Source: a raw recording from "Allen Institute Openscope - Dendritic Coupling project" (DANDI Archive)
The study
Awake head-fixed mice, free to run on a wheel, are habituated to Gabor-patch sequences and natural movies whose patterns are violated in later sessions. A dual-beam two-photon mesoscope images two depths at once to ask whether coupling between apical dendrites and cell bodies depends on how well visual input matches predictions.

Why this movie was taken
It is a session without violations. Female mouse 662470 (Rbp4-Cre;Camk2a-tTA;Ai93, 85 days old), posteromedial visual area; GCaMP6f in layer 5 pyramidal neurons, brighter when calcium rises. Left: nominal depth 19 µm, aimed at apical dendrites. Right: 355 µm, aimed at cell bodies. A bright cell can ghost at the same spot in the other panel (crosstalk). Blank screen 0 to 9.9 s, then Gabor sequences to 50.2 s (four 0.3 s images, 0.3 s blank, every 1.5 s). Running (2.5 s means): 0 cm/s until 22.5 s, then 0 to 4 cm/s, highest at 27.5 to 30 s. Clip 0 to 50.18 s, 160 frames; three raw frames (9.5 Hz) averaged per frame, about 0.3 s, so single images are barely resolved. Motion-corrected and denoised by the authors; fixed contrast set separately per panel, gamma 0.7. Scale not recorded; orientation may be rotated or mirrored.

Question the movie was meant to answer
Does calcium activity in either plane change over time, with the stimulus or with running, and is it related between the two planes?

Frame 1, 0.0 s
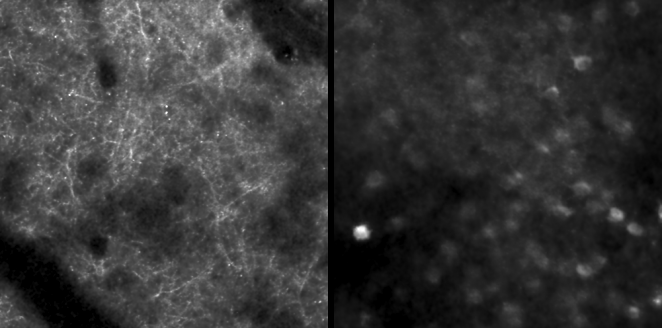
Layer 5 pyramidal neurons span the cortical depth. Each soma sends an apical dendrite up to a tuft in layer 1, where feedback from other areas arrives, while basal dendrites near the soma receive more local and feedforward input. In other work, tuft calcium comes from back-propagating action potentials, NMDA spikes and dendritic calcium spikes, whereas somatic GCaMP6f mainly follows firing. Comparing the two depths asks how tightly these compartments are coupled, first in a blank screen, then during expected Gabor sequences and bouts of running.

In the shallow plane, fine processes and bright puncta, probably tuft branches cut along or across their length, form a dense mesh interrupted by unlabelled dark bands and holes that are probably pial and penetrating vessels. In the deep plane, scattered somata sit in dim neuropil, several with a darker centre, as expected when GCaMP stays out of the nucleus. The animal is still and the screen blank, and most somata are dim, consistent with low calcium. One soma at the margin of a dark, possibly vessel-shadowed region is far brighter: it may be firing in a burst, or it may be overfilled with indicator, with chronically high calcium. Only whether it fades can separate these. No tuft branch can yet be assigned to a soma.

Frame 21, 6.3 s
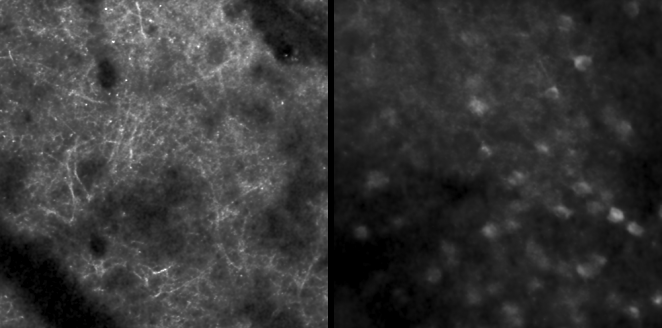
Layer 5 neurons are spontaneously active, mostly each in its own brief episode, although the screen is blank and the mouse is still. The very bright soma fades sharply between 0.3 and 2.2 s and stays dim, which settles the earlier question: it was in a calcium transient, probably from a burst of spikes, and was not chronically overfilled. Across the field, two adjacent blurred somata take turns, one peaking at 0.6 s and its neighbour at 2.2 s. Another soma flares at 4.4 s, just after one at the field margin, and a further one peaks at 6.0 s. This staggered order argues against one shared drive.

In the shallow plane, a short stretch lights up at 4.1 s. At 6.0 s about six separated stretches brighten in the same image, two of them beside a dark hole, and they are already fading at 6.3 s. Such a joint flash fits one tuft filled with calcium by back-propagating spikes or a dendritic spike, so it can happen without running or a stimulus; layer 5 axons remain possible. Nothing of that shape appears in the deep plane, so crosstalk is unlikely. The soma that rises at 6.0 s is a candidate partner, but one coincidence is not yet evidence of coupling.

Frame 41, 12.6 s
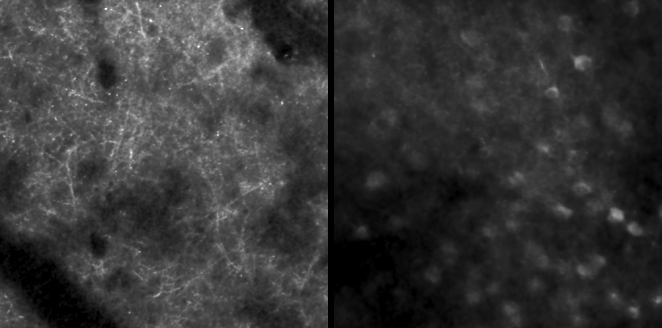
Layer 5 neurons keep firing in separate episodes before the stimulus, and the Gabor sequences starting at 9.9 s bring no population-wide rise in either plane. A soma beside the dark region jumps to its peak at 6.9 s, as does a faint blurred glow that is probably a cell out of focus; both are down by 8.5 s. In the same image several separated tuft stretches light up, including one beside a dark hole, and are nearly gone by 7.3 s. That one stretch flashes again by itself at 9.2 s while the soma stays low, so it is probably not simply that soma's dendrite.

Soon after onset one soma at the field margin brightens, peaking at 11.0 s, and two faint tuft stretches, far from its matching position, brighten with it at 10.7 to 11.0 s. They could belong to the same neuron, but the event needs to repeat. The other somata stay near their earlier levels through 12.6 s; sparse tuning or familiarity could explain this. A thin process near one soma stands out at 12.6 s; it could be an active dendrite or a small focus shift.

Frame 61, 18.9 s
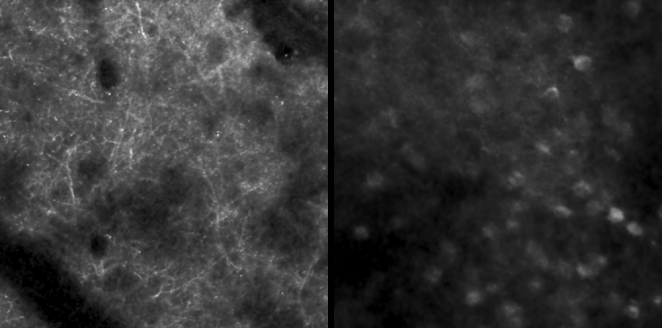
Layer 5 neurons stay sparsely active through the first several seconds of Gabor sequences, with the mouse still stationary. The clearest event is in both planes: the soma at the field margin that fired at 11.0 s rises at 12.9 s, peaks at 13.3 s and falls by 14.8 s, consistent with calcium clearing after a spike burst. The same two tuft regions that brightened with it before flare again at 12.9 and 13.3 s, more strongly, as short stretches and puncta, and are dim by 13.6 s. A repeated match in timing makes this a good candidate for one neuron's soma and tuft, with the thin tuft branches clearing first; two cells driven together would look alike.

Other cells do not follow, and no repeated population-wide response appears. A small cell body with a thin attached process fires alone, peaking at 14.2 s. At 18.6 s the short tuft stretch beside a dark hole flashes again, with only a weak rise in one deep soma.

The thin deep process seen at 12.6 s fades after 13.6 s; dendritic calcium or a small focus shift could explain it. The bright soma pair barely changes, suggesting steady baseline fluorescence.

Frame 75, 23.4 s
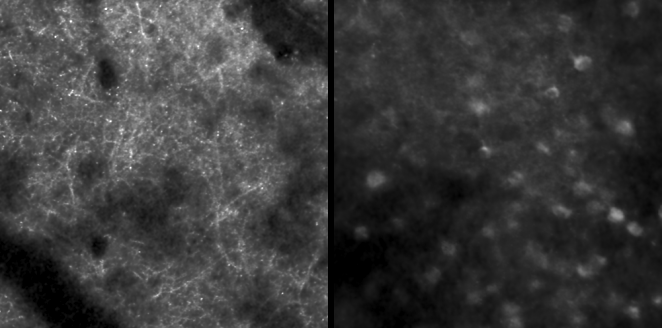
Layer 5 neurons become more active, but still one after another, and the first cells rise before running begins. A soma beside the dark region is strongly lit from 21.1 s, peaks at 21.5 s, then declines through 23.4 s, consistent with a spike burst followed by slower calcium clearance and GCaMP6f decay. A small cell body with a thin process peaks at 21.1 s and dims partly. A blurred soma starts rising at 22.1 s and peaks at 22.4 s, on the edge of the first running period at 22.5 s, and another brightens modestly at 23.4 s. Arousal could contribute to these two, but so could chance or the stimulus.

In the shallow plane, one short process flashes at 21.1 to 21.5 s and has largely faded by 21.8 s, while the slower-fading soma remains bright. Nothing matches its shape in the deep plane, so crosstalk is unlikely; its link to either active soma remains unknown. By 23.4 s puncta stand out widely while some long branches weaken, more probably a small tissue shift with movement than widespread tuft calcium.

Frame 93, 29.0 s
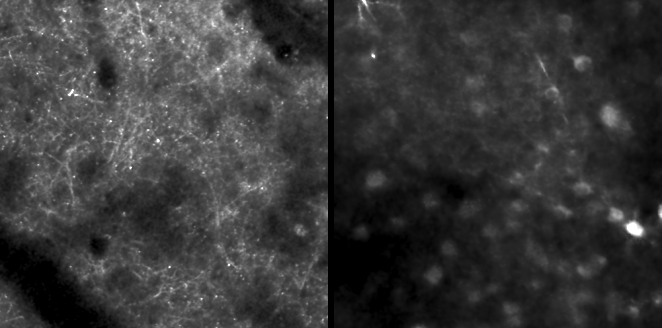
Layer 5 neurons now produce the clearest dendritic events so far, while the mouse is running. At 24.3 to 24.6 s several separated tuft branches light up together and are dim by 25.2 s, probably parts of one neuron's tuft filled with calcium by back-propagating spikes or a dendritic spike. A soma near the dark region rises and peaks with them and decays more slowly, to near baseline by 27.1 s. In a recording of the same field a day earlier, these branches and this soma also flared together, with the mouse still, so they probably belong to one neuron whose soma-tuft events do not need running. A second set of stretches, weakly lit at 24.0 s, brightens at 25.6 s, and a third flashes at 26.8 s, neither with a clear new soma; their cell bodies may lie outside the imaged plane.

Somatic activity stays staggered: one round soma flares at 27.8 s, a blurred soma is still rising at 29.0 s, and one of the previously steady pair then fires strongly, so its earlier brightness did not mean it was silent. The round spot at the matching position among the tufts is probably its crosstalk ghost. Deep processes and a punctum strengthen gradually from 26.2 s, more likely a running-related focus shift than calcium alone.

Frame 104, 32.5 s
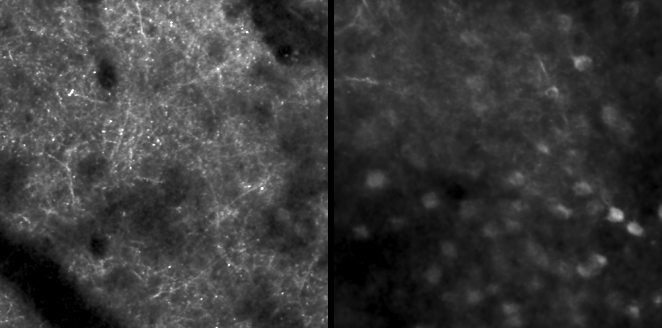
Layer 5 neurons stay active one after another as running passes its peak, with no shared rise across the field. The strongly firing member of the soma pair falls steeply from 29.4 to 30.9 s, as calcium clears and GCaMP6f unbinds. Its ghost among the tufts disappears too, supporting crosstalk. The blurred soma peaks at 29.4 s and at first loses its extra signal about as fast, to roughly a third by 30.6 s, so both look like ordinary clearance after a burst. Beside the dark region, one soma peaks at 30.0 s and again at 30.9 s, when its out-of-focus neighbour peaks too; both are much dimmer by 31.9 s. Their overlap could reflect shared input or chance.

A short deep process flares at 29.7 to 30.3 s, then dims, while the rest of its surroundings change little, so dendritic or axonal calcium is more likely than focus. The deep processes and punctum that strengthened earlier fade gradually, fitting a reversing tissue shift. Another thin deep process appears at 32.2 s; its cause is still open.

Among the tufts, a straight process, a curved branch and a short stretch rise together, weakly and briefly, at 32.2 s. Their shared timing suggests one lightly active tuft, without a clear somatic partner.

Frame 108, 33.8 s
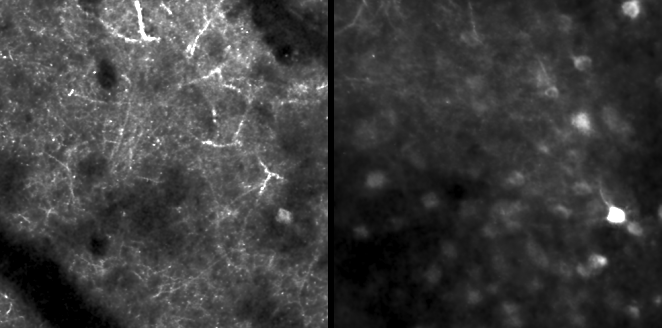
Layer 5 neurons now produce the strongest near-simultaneous activity so far, in both compartments. One member of the soma pair, creeping up since about 32 s, brightens sharply at 33.5 s and is saturated at 33.8 s, probably from a spike burst, and its attached dendrite brightens with it while its partner does not join. A blurred soma and one at the field margin also light up, and a fourth strengthens. In layer 1, a thick branch flares at 33.5 s with hints of others; by 33.8 s many separated branches are bright. Such rapid spread fits back-propagating or dendritic calcium spikes, in one large tuft or several.

Several somata are active, so no branch can be assigned. The blurred soma jumps with the branches between 33.5 and 33.8 s and fits their timing best. The thin deep line matching the thick branch is probably crosstalk, as is the round spot among the tufts. Because earlier sequences evoked nothing comparable, the Gabors alone do not explain it. The deep process that appeared at 32.2 s faded quickly while its surroundings stayed stable, favouring brief calcium.

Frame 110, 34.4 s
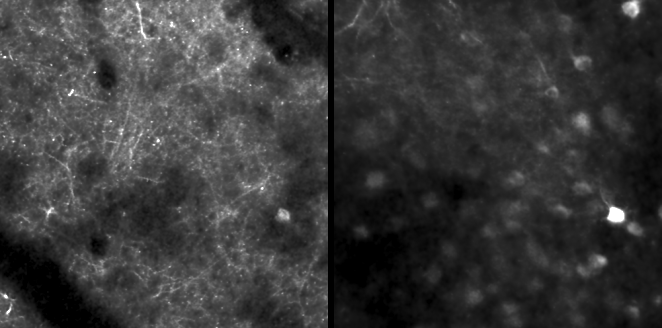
Layer 5 tufts clear their calcium quickly, while the active somata lag behind. Most branches that flared at 33.8 s lose more than half their extra signal by 34.1 s and are near the background mesh by 34.4 s. This shared decline supports a brief common event, in one tuft or several. The thick branch stands out longest, but it also flared brightest: where its signal stays below the display limit it falls about as fast as the others, so no slower clearance in thick dendrite is shown.

The saturated soma itself looks constant. Its ghost among the tufts, which is not saturated, still brightens to 34.1 s and has begun to fall by 34.4 s, so the cell probably kept firing a little after the tuft flash and is now starting to clear. A soma at the field margin also peaks at 34.1 s. The blurred soma, and more slowly a lower active soma, dim over the same interval, keeping them as candidate partners.

Two further tuft stretches, beside and across the vessel-like band, stand out at 34.1 s as the others fall, probably a separate dendritic event. Deep processes and a small cell body appear sharper at 34.4 s, perhaps another small focus shift.

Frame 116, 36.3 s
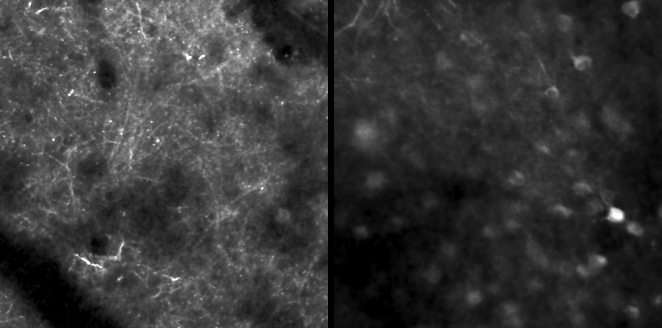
Layer 5 neurons go back to separate events, two of which pair a newly active soma with tuft calcium. At 34.7 s a deep soma lights up in the same image as two short tuft stretches and a strengthening spot near the vessel-like band; the tuft signals are nearly gone by 35.3 s, while the soma fades by about 36 s. At 36.3 s several widely separated branches flash as a blurred soma brightens sharply. Their shapes and positions do not match, so crosstalk is unlikely. Back-propagating spikes could link these pairs, with thin branches clearing calcium faster than somata, but shared identity is unproven. Other stretches peak at 35.7 s and vanish by 36.0 s with no new bright soma, so their source may be unimaged or local.

The saturated soma is now slowly declining. Its ghost has already dimmed strongly by 35.0 s, suggesting the display limit hid the early decay. The blurred and margin somata active earlier also fade.

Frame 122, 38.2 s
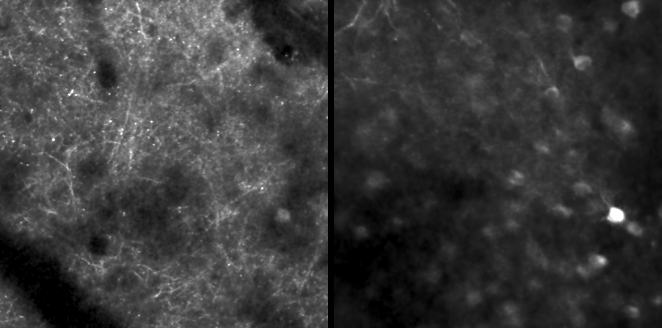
Layer 5 tufts fire two overlapping dendritic events, probably in different neurons because the sets of branches are offset in time. The branches around the dark hole that lit at 36.3 s peak at 36.6 s and dim by 37.2 s. A second set, a long straight process, a curved branch and a short stretch, rises together at 36.6 s, peaks at 36.9 s and is near baseline by 37.6 s. Small protrusions on the short stretch look like spines, favouring dendrite over axon. Such synchrony fits back-propagating or dendritic calcium spikes.

In the deep plane, the blurred soma stays bright through 36.6 s, then fades, keeping it a candidate for the first set. The declining soma of the pair brightens again by 36.9 s, probably from new spikes, and its ghost returns too. A margin soma peaks at 36.9 to 37.2 s. Both are candidates for the second set, though their clear rises follow its onset. Another soma strengthens around 37.6 s without comparable tuft activity, so the planes remain only loosely matched.

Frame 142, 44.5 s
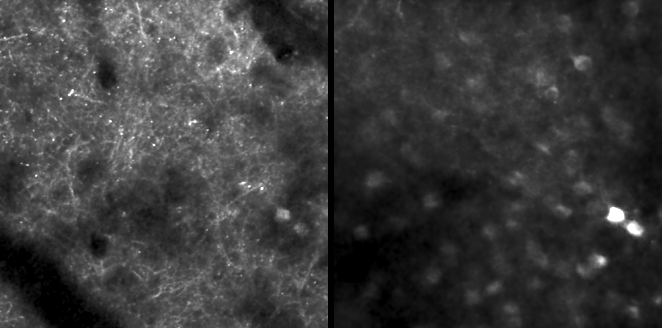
Layer 5 neurons keep firing separately until both members of the soma pair are strongly active together at 44.2 to 44.5 s. The first fires again at 38.5 s: its display is near saturation, but its ghost among the tufts doubles. It dims to about 41 s, recovers only partly, and fires afresh by 43.2 s. Its partner stays dim until 43.9 s and flares at 44.2 s, so it was probably recruited by a separate burst. A third soma below them rises at the same moment. Shared input is possible, but so is chance. Two spots appear among the tufts at the pair's positions, confirming the ghost reading.

In layer 1, a short stretch is bright at 38.8 to 39.1 s. The largest dendritic event here peaks at 39.8 s: the branches around the dark hole that flared at 36.6 s light up again, with several stretches further along, and are dim by 40.7 s. The repeat suggests one tuft invaded twice by back-propagating or dendritic calcium spikes. The blurred soma that rose with it the first time stays flat, which weakens that pairing; its source may be unimaged. Scattered short stretches follow at 41.3 s. At 44.2 s beaded stretches brighten with the pair. They are candidates for the partner's tuft, but cannot be assigned.

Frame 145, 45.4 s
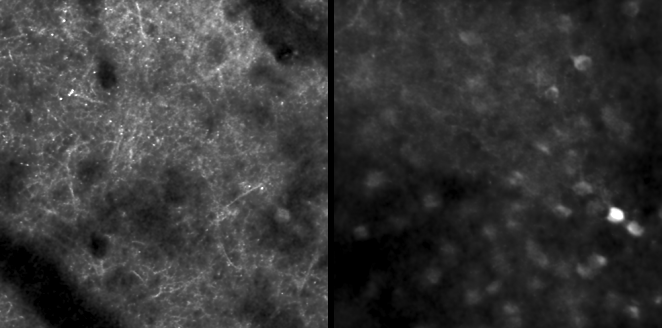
The two neighbouring layer 5 neurons come out of their joint activity together. One soma dims steadily from 44.5 to 45.4 s, its darker, probably nuclear, centre reappearing as calcium clears. The other still looks saturated, but its ghost among the tufts falls in step: both signals lose nearly half their extra brightness within 0.3 s and about three quarters or more by 45.4 s. The apparent difference is therefore mainly the display limit, and both cells probably stopped bursting at about the same time. A soma nearby also fades, without any wider population change.

In layer 1, the short beaded stretches that accompanied the pair are mostly dim by 44.8 s, again faster than the somata. No other tuft branch takes over. A long, straight process beside one beaded stretch is easier to see once its neighbours dim, but its own signal is steady, so it is probably resting indicator in a labelled dendrite or axon.

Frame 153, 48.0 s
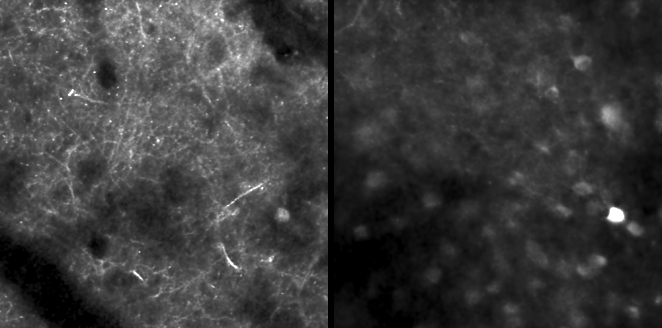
Layer 5 neurons show two separate events here, one mainly somatic and one across the tufts. The saturated soma dims until 46.7 s, with internal structure reappearing, then saturates again by 47.0 s, probably from fresh spikes. Its attached dendrite strengthens and its ghost among the tufts peaks at 47.3 s, then declines to 48.0 s, while its partner stays low: their joint activity was not lasting coupling. No broad tuft flash accompanies this burst at any moment from 46.7 to 47.7 s, so its spikes may fail to fill its tuft or its tuft may lie outside the imaged plane.

At 48.0 s a long straight process, a curved branch and a short stretch near the large vessel flare together as a blurred soma lights up. This fits back-propagating or dendritic calcium spikes, with that soma a candidate source. They are different branches from those that flared at 36.9 s, so another tuft is probably active. The same soma brightened near 29.4 and 39.4 s without these branches, so the pairing is uncertain; weaker firing might not have reached the tuft.

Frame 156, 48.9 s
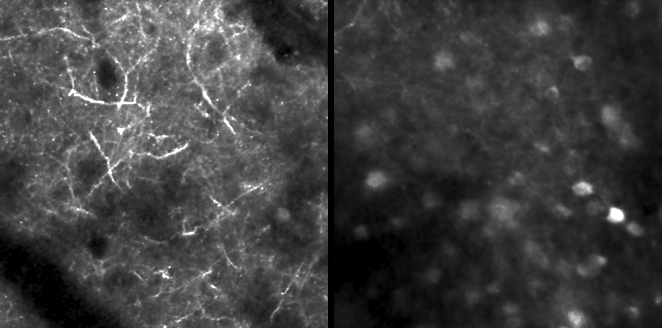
Layer 5 tufts produce the most extensive dendritic event so far, just after a smaller one ends. The straight process, curved branch and short stretch peak at 48.3 s and weaken by 48.6 s, while the blurred soma fades more slowly and remains a candidate source. A soma near the saturated cell and a second blurred soma also peak as these branches peak, although the branches were already lit at 48.0 s before that soma moved. A second, different set of branches is faintly raised at 48.6 s and flares at 48.9 s, including a forked branch around the dark hole. Its continuous fork and joint rise favour a back-propagating or dendritic calcium spike invading connected branches, but the wide spread may involve several tufts.

In the deep plane, the soma near the saturated cell is already falling as these tufts flare, so it fits this event less well. Better-timed candidates peak at 48.9 s: a soma at the field margin, a blurred glow and two other blurred somata. A soma beside the dark region rises slightly earlier. None can be assigned. The saturated soma's fading ghost suggests its calcium is declining again.

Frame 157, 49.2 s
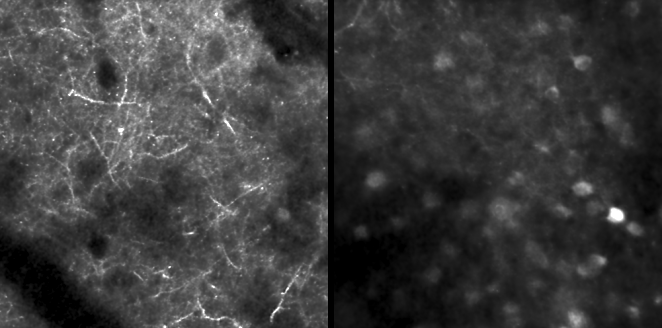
Layer 5 tufts lose about half the extra signal of the large calcium event within 0.3 s, while a different set of branches takes over. The forked branch around the dark hole and the separated branches that flared with it weaken together at 49.2 s. The fork's arms look nearly gone and the horizontal branch stays prominent, but both have fallen to about half; the horizontal branch simply started brighter. The parallel decline supports a common event. Two straight segments elsewhere keep about two thirds, so they may belong to another tuft or have been driven slightly longer.

Near the lower edge of the shallow plane, a branched process and a long process near it begin to rise at 48.9 s and peak at 49.2 s, too late to be a simple part of the first event. They probably belong to another neuron.

In the deep plane, the soma beside the dark region, the blurred glow and the margin soma dim partly alongside the first tufts, so all remain candidates for that event. No soma newly brightens with the lower-edge branches, so their source may be unimaged or firing too weakly to stand out.

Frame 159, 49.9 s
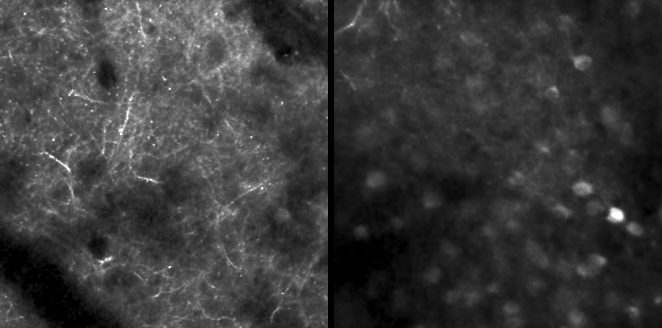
Layer 5 tufts switch from one dendritic event to another, and the new one probably repeats an earlier pattern. At 49.5 s the straight process, a curved branch and a short stretch with spine-like protrusions flare together, with another stretch beside a dark hole near the large vessel. The first three are the branches that flared at 36.9 s, and weakly at 32.2 s, but not those of 48.3 s, suggesting that one tuft is repeatedly invaded by back-propagating or dendritic calcium spikes. They remain bright at 49.9 s, so calcium is lasting longer than in many earlier flashes, perhaps through continued spiking.

No deep soma brightens comparably at 49.5 s. The two somata that rose near the 36.9 s event do not rise now, which weakens them as partners; this tuft's cell body may be unimaged or its firing too weak to stand out. The previous branches clear, and the lower-edge branches dim by 49.9 s. A soma at the deep field margin fades too, but it had peaked before those branches did, so it fits them poorly. The saturated soma is declining: its ghost has faded steadily since 47.3 s and its own signal now falls as well. The two planes remain loosely matched.

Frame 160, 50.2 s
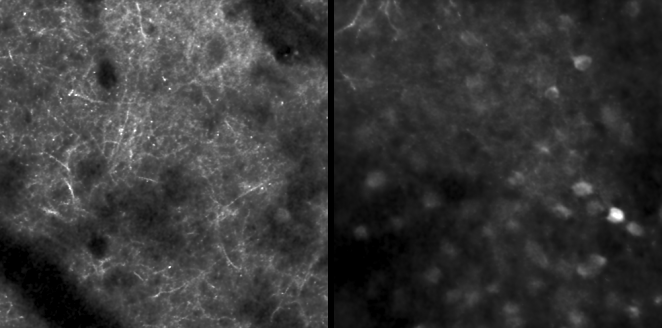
Layer 5 tufts clear their latest dendritic event together. The straight process, the upper part of the curved branch, the spine-bearing stretch and the stretch beside the dark hole all dim sharply by 50.2 s. This shared fall supports a common event, probably in one tuft, whose calcium is pumped out once spiking stops. The lower part of the curved branch instead brightens, with a short stretch near it. That part also flashed without the upper one at 6.9, 9.2 and 18.6 s, so it probably belongs to another neuron that overlies it.

No deep soma newly brightens with that stretch. The saturated soma keeps dimming, consistent with declining calcium, and its neighbours change little.

Over the whole movie, both compartments change, mostly cell by cell. Small multi-branch tuft flashes occur while the mouse is still (6.0, 6.9 and 13.3 s), and the larger ones come after running begins. In the same mouse a day earlier, large multi-branch events occurred before any running, so running is not required, though it may raise activity, as it does in primary visual cortex without changing soma-tuft coupling (PMC6974354). One pairing, at 24.6 s, recurs in that earlier recording and is probably a single neuron; most other tuft events have no secure partner.

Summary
Layer 5 pyramidal neurons combine input arriving near the soma with feedback onto layer 1 tufts; back-propagating spikes and dendritic calcium spikes can link the two. Here GCaMP6f shows both compartments active mostly cell by cell. In the blank screen and early Gabor sequences, single somata brighten and fade in turn (the brightest at 0 to 2 s, others at 4.4, 6.9, 13.3 and 21.5 s), with small multi-branch tuft flashes at 6.0, 6.9 and 13.3 s. After running starts at 22.5 s, larger sets of branches light together at 24.6 and 26.8 s. At 33.5 to 33.8 s many branches and several somata rise almost together. Different branch sets follow at 36.3 to 36.9 s, one of them recurring at 39.8 s, and in a late run from 48.0 to 49.9 s, most extensively at 48.9 s. Tuft flashes typically lose half or more of their extra signal in about 0.3 s, whereas somata usually take about 0.3 to 0.9 s. One soma of a neighbouring pair stays loaded with calcium for much of the time after 33.5 s; its unsaturated ghost reveals separate bursts at 34.1, 37.2, 38.5, 43.2, 44.5 and 47.3 s. Its partner joins strongly only at 44.2 to 44.5 s.

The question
Partly. Calcium clearly changes in both planes (0 versus 2.2 s for somata; 33.8, 39.8 and 48.9 s for tufts). Gabor onset brings no shared rise, and neither plane clearly follows the 1.5 s sequence cycle, but responses to individual 0.3 s images cannot be judged. The largest tuft events come after running began, yet mostly after its peak at 27.5 to 30 s. The same mouse a day earlier, in a similar session, produced large multi-branch events before it ran, so running is not required and any effect is suggestive only. The planes are related in part. The branches and soma active together at 24.6 s were also active together in the earlier recording, so they are probably one neuron. A margin soma and two tuft regions rise together at 11.0 and 13.3 s. Other sets, such as those at 39.8 and 49.5 s, recur without a consistent soma. In primary visual cortex almost all tuft events are also seen in the soma, while about 40% of somatic events attenuate before the tuft (PMC6974354), so unmatched tuft events here may come mostly from unimaged somata.

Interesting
1. Tuft patterns repeat. A straight process, curved branch and short spine-bearing stretch flare at 36.9 and 49.5 s, and weakly at 32.2 s; branches around a dark hole flare at 36.6 and 39.8 s; the 48.3 s set is different again. Each is probably one tuft invaded repeatedly, though co-driven cells are possible. I am fairly sure of the repeats, moderately of the single-cell reading. Branch-by-branch correlation across the session, then tracing in an image stack, would test this.

2. Tufts dim before somata. Faster calcium extrusion in thin dendrites, where membrane per volume is high, could explain it. Thin branches do not reliably dim before thicker ones, however: at 34.1 and 49.2 s bright, thick-looking branches fall about as fast as the others once the display limit is allowed for. I am fairly sure of the timing, less of the cause. Comparing decay with diameter along one traced cell would test it.

3. One soma bursts about as strongly at 34.1, 38.5 and 47.3 s, judging by its ghost, yet the broad tuft flash of 33.8 s accompanies only the first. That flash therefore probably belongs to other cells, such as a blurred soma that fires strongly only then. The pair cell's own spikes may fail to invade its tuft, or its tuft may lie elsewhere. I am moderately sure. Sparse labelling with simultaneous soma-to-tuft imaging would separate these.

